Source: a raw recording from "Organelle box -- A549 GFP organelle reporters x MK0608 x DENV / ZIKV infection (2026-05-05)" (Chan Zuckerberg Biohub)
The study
Live A549 human lung adenocarcinoma cells carry one GFP organelle marker and one mCherry virus reporter. They are uninfected or infected with dengue or Zika virus, with MK-0608 (an inhibitor of viral genome replication) or its solvent DMSO, and are imaged on a spinning-disk confocal every 6 h.

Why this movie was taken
It is one of 16 fields of the uninfected DMSO control (well E2), for comparison with Zika-infected and MK-0608-treated wells. Fields of a well may overlap. Top left: GFP-SEC61B, marking endoplasmic reticulum. Top right: label-free phase, one plane. Bottom left: mCherry pAL17, a Zika translocation sensor; from general knowledge, not the record, such sensors are anchored in the endoplasmic reticulum and enter the nucleus when viral protease cuts them. Bottom right: merge, GFP green, mCherry magenta. Four frames: 0, 6, 12, 18 h after the first; 0.353 µm per pixel. GFP is a maximum projection that may not span the cells' depth. Contrast is fixed, gamma 0.7; the brightest parts can saturate. No bleaching, drift or focus correction. Cells can move, divide or detach unseen between frames.

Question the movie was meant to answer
Without virus or drug, how do the cells, the endoplasmic reticulum marker and the sensor's distribution look over 18 h, and does anything change?

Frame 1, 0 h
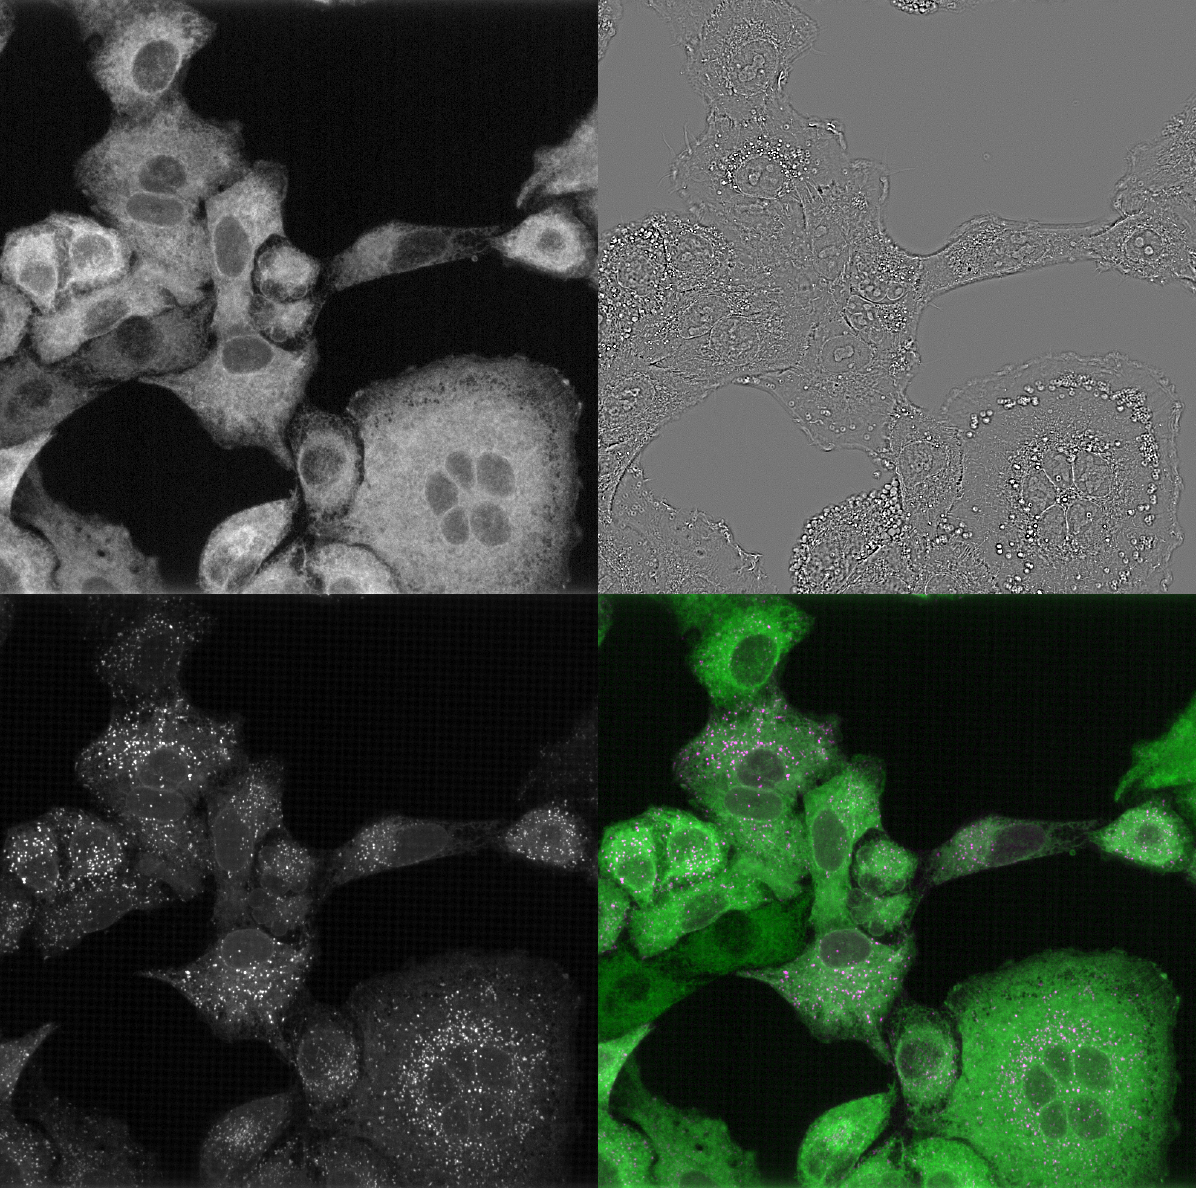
These A549 lung carcinoma cells carry GFP-SEC61B, a subunit of the translocon through which new proteins enter the endoplasmic reticulum (ER), so the marker outlines the ER and the continuous nuclear envelope. Flaviviruses such as Zika replicate on remodelled ER membranes, and their protease should cut the ER-anchored sensor and release mCherry into the nucleus. With neither virus nor drug, this well shows how much ER change and nuclear mCherry the cells produce on their own.

The cells are spread and attached, in a loose island with bare substrate around it. SEC61B fills the cytoplasm, rims the nuclei and leaves their interiors dark, with no obvious large perinuclear mass. The sensor gives a faint cytoplasmic and nuclear-rim signal plus many bright puncta, probably lysosomes holding degradation-resistant mCherry, or aggregates. No nucleus stands out strongly, though several hold a dim signal that sets the baseline. Sensor level varies: some GFP-positive cells have almost none, so they could report little.

One giant cell holds five clustered nuclei in a shared cytoplasm, probably from failed divisions or fusion, so multinucleation here needs no virus. Its refractile granules, possibly lipid droplets or vesicles, lie mostly toward the periphery, while its sensor puncta gather nearer the nuclei, suggesting they are largely different compartments.

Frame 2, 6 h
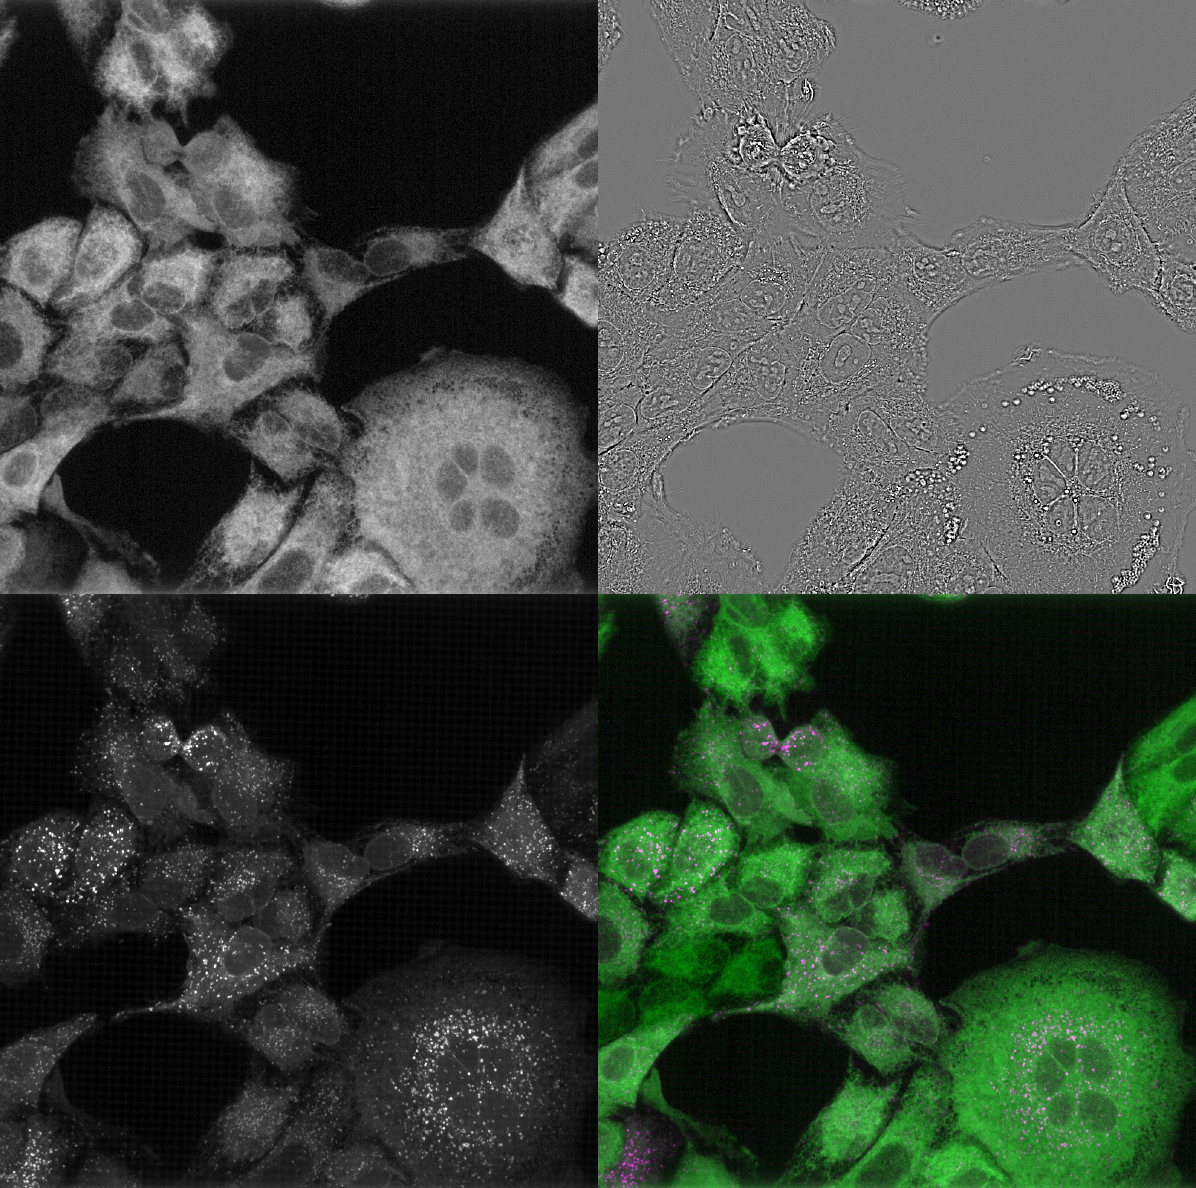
The cells keep dividing and spreading over bare substrate, which falls from about 44% to 40% of the field. In the upper island, two small mirror-image bodies joined by a narrow neck look like daughters late in cytokinesis. Both carry bright sensor puncta and refractile granules, and the puncta-rich, granule-ringed cell there at 0 h is the likely mother, so such puncta probably pass to daughters. Pairs of nuclei now lie where single ones were, beside the giant cell and in the thin strand of cells; division is plausible, but migration could do the same between frames. The two neighbouring cells without detectable sensor at 0 h are now a contiguous group of about four. Both may have divided and passed on the missing expression, though some may have entered from outside the field.

SEC61B still fills the cytoplasm and rims the nuclei, with no obvious new perinuclear mass. No nucleus fills strongly with sensor, so division has not visibly raised nuclear mCherry above its dim baseline.

The giant cell keeps five nuclei and its perinuclear puncta, while its peripheral granules form a less even arc. Granules look sparser in several island cells, perhaps consumed or dispersed, though one unfocused phase plane could also explain it.

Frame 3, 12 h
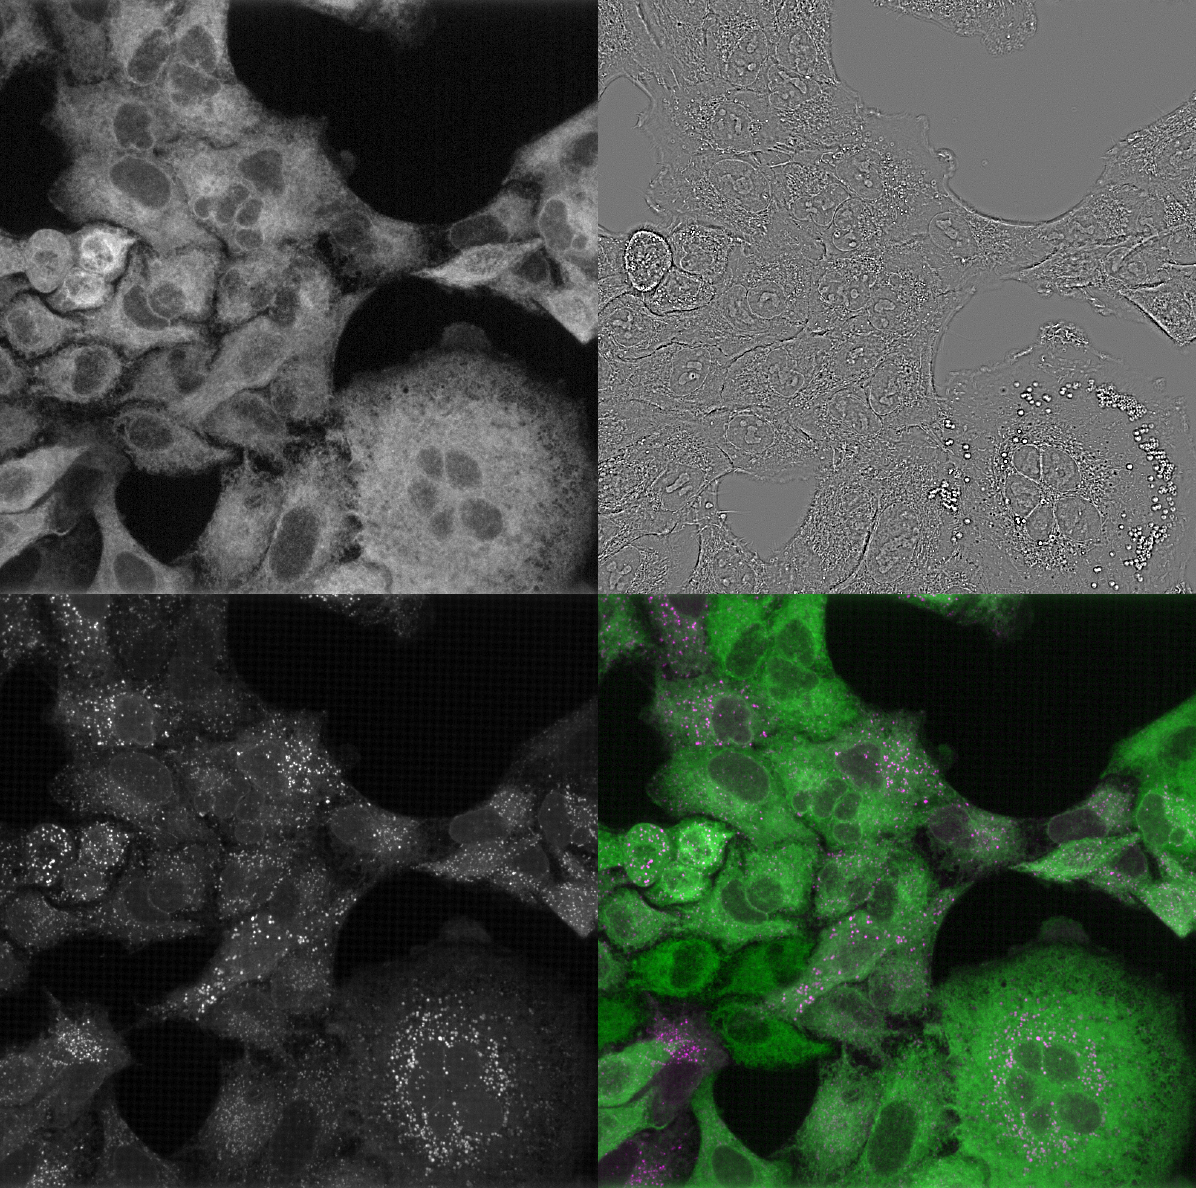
The island closes up faster, as expected of uninfected A549 cells that migrate and proliferate: bare substrate falls from about 40% to 26% of the field. The upper cluster has spread and joined the main sheet, and the bare gap beside the giant cell has shrunk; migration and spreading alone could do this. Cells with little SEC61B but ordinary sensor puncta have also moved into the lower gap.

The neck joining the two daughters is gone. Two flattened, puncta-rich cells now lie nearby, probably the same daughters, separated and re-spread; their granules are much less conspicuous than when they were rounded. At the island's outer edge, three compact puncta-rich cells sit where two lay before, one nearly spherical. In the sphere, SEC61B and sensor are both weak in an irregular central patch and the smooth nuclear rim is gone, as when chromosomes condense and the nuclear envelope breaks down. One division plus a second cell entering mitosis therefore fits better than stress. This group has been among the brightest for SEC61B since 0 h, so the cells probably express more of it; the sphere is no brighter than its neighbours.

One upper cell now holds a cluster of about four small nuclei, possibly from faulty chromosome segregation, though it may have migrated in.

The giant cell keeps five nuclei in a new arrangement and its peripheral granules, and fewer sensor puncta lie over the nuclei. No nucleus fills strongly with sensor, so the baseline holds.

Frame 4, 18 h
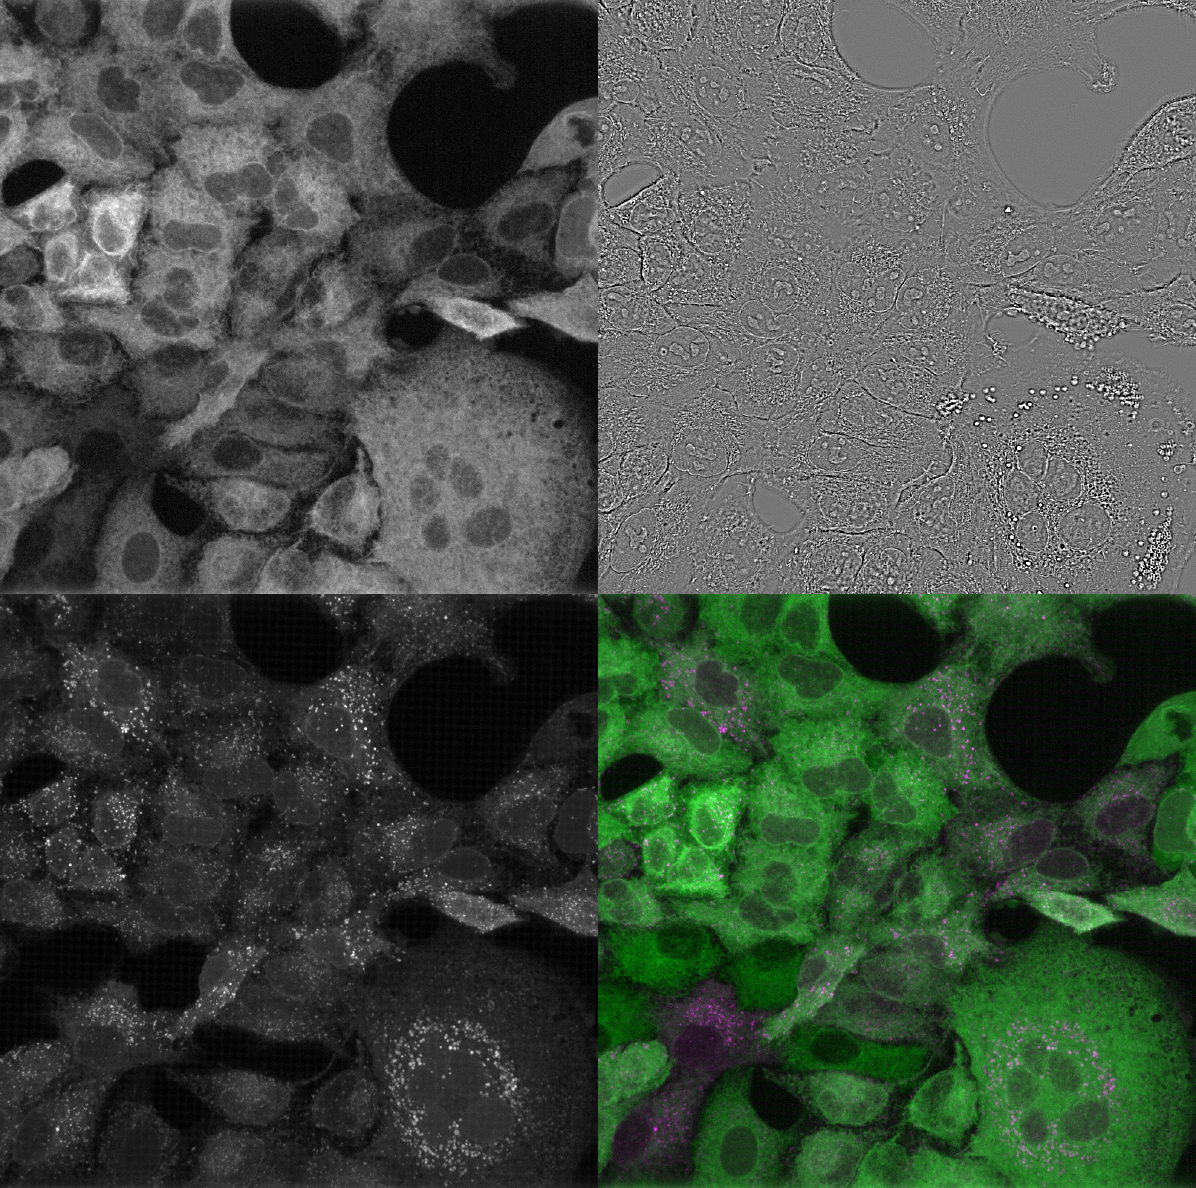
The uninfected cells have nearly closed the sheet, leaving about 13% of the field bare. Cells at the upper edge have spread down to meet the island, splitting the large gap in two, and the gap beside the giant cell has shrunk to a small opening. The smooth, concave borders of the remaining gaps suggest edge cells under tension, perhaps from actin cables as in other epithelia (PMC4309897). Beside the giant cell's gap, a narrow, SEC61B-bright cell is now full of refractile granules, perhaps because it has contracted into a thicker shape.

Where three compact puncta-rich cells sat, four angular ones now lie. The rounded cell was therefore probably mitotic rather than dying, with puncta again in its likely daughters. Their SEC61B remains bright, which fits a group that simply expresses more marker.

The four-nucleus cluster cannot be traced confidently, but lobed nuclei nearby show that irregular nuclei occur without virus. The giant cell keeps five nuclei ringed by sensor puncta, while its granules form separate peripheral clumps. Its SEC61B signal has dimmed by about a quarter since 0 h, as has the field's; bleaching, thinning as cells spread, lower expression or focus could each contribute.

Across 18 h, SEC61B shows no consistent new perinuclear mass and no nucleus fills strongly with sensor. The giant cell's dim nuclear sensor is steady. The two GFP-poor cells stand out because they lack SEC61B, and their nuclei are as dim as their neighbours', so the uninfected baseline holds.

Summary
The ER runs through the cytoplasm and continues into the nuclear envelope, and GFP-SEC61B marks both. The mCherry sensor should stay on ER membranes until viral protease frees it to enter the nucleus, as in a published flavivirus reporter (PMC9640912), so without virus it should stay put.

At 0 h the cells form a loose island, with about 44% of the field bare. By 6 h two daughters are in late cytokinesis, and by 12 h their neck is gone. Also at 12 h, three compact cells replace a pair at the island's edge; one is rounded, with the look of mitosis. By 18 h four cells lie there, which fits continued division. Migration, spreading and division probably all help close the sheet, which is about 13% bare at 18 h.

Through this, SEC61B keeps filling the cytoplasm and rimming nuclei, though it dims. The sensor remains faint in cytoplasm and nuclear rims, with bright puncta that are probably lysosomal or aggregated. A giant cell keeps five nuclei throughout and shows no visible division.

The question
The movie answers it partly: clearly for what is visible in this field, not for the whole control. All four frames show cytoplasmic and nuclear-rim SEC61B without a consistent new perinuclear mass, and no nucleus fills strongly with sensor. What changes is mainly crowding, cell shape and cell number. SEC61B also dims by about a quarter over 18 h, in the giant cell and in the field, while the giant cell's dim nuclear sensor stays level. Bleaching, cell thinning, lower expression and focus are not separable here. The compact SEC61B-bright group was bright from the start.

Dim nuclear signal, puncta, irregular nuclei and multinucleation therefore occur without virus. Two other fields of this well also keep their nuclei dim and form no comparable ER masses, though they may overlap this one. In two fields of the Zika-infected well, many nuclei fill with sensor and dense SEC61B masses form beside nuclei by 12 to 18 h, so the sensor redistributes with infection and this baseline is informative. Six-hour gaps and one well leave brief or small changes untested.

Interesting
Refractile granules fade in several island cells after 0 h, yet the giant cell keeps large clumps. If they are lipid droplets, proliferating cells may consume or dilute them. But granules are conspicuous in the dividing pair at 6 h, inconspicuous once the cells re-flatten, and appear in a contracted cell at 18 h, so cell height in one phase plane may explain much of this. A neutral-lipid dye with z-stacks, with and without a lipase inhibitor, would test it.

The giant cell's puncta already surround its nuclei at 0 h, with others lying over them; by 18 h those over the nuclear cluster are about a third as dense, leaving a clearer ring. Microtubule motors may gather lysosomes there, or a thinning cell may squeeze them off the nuclei; dimming or focus may hide some. The rearrangement is fairly clear, its cause a guess. LAMP1 and tubulin staining with z-stacks, then nocodazole, would test it.

Some GFP-positive cells have no detectable sensor: two neighbours at 0 h, about four from 6 h on, still close together. They may be a clone that silenced or never received the reporter, and infection there could be missed. The absence of sensor is clear; shared descent is likely but untracked. Lineage tracking at shorter intervals, mCherry sorting and viral-antigen staining of infected wells would test both ideas.

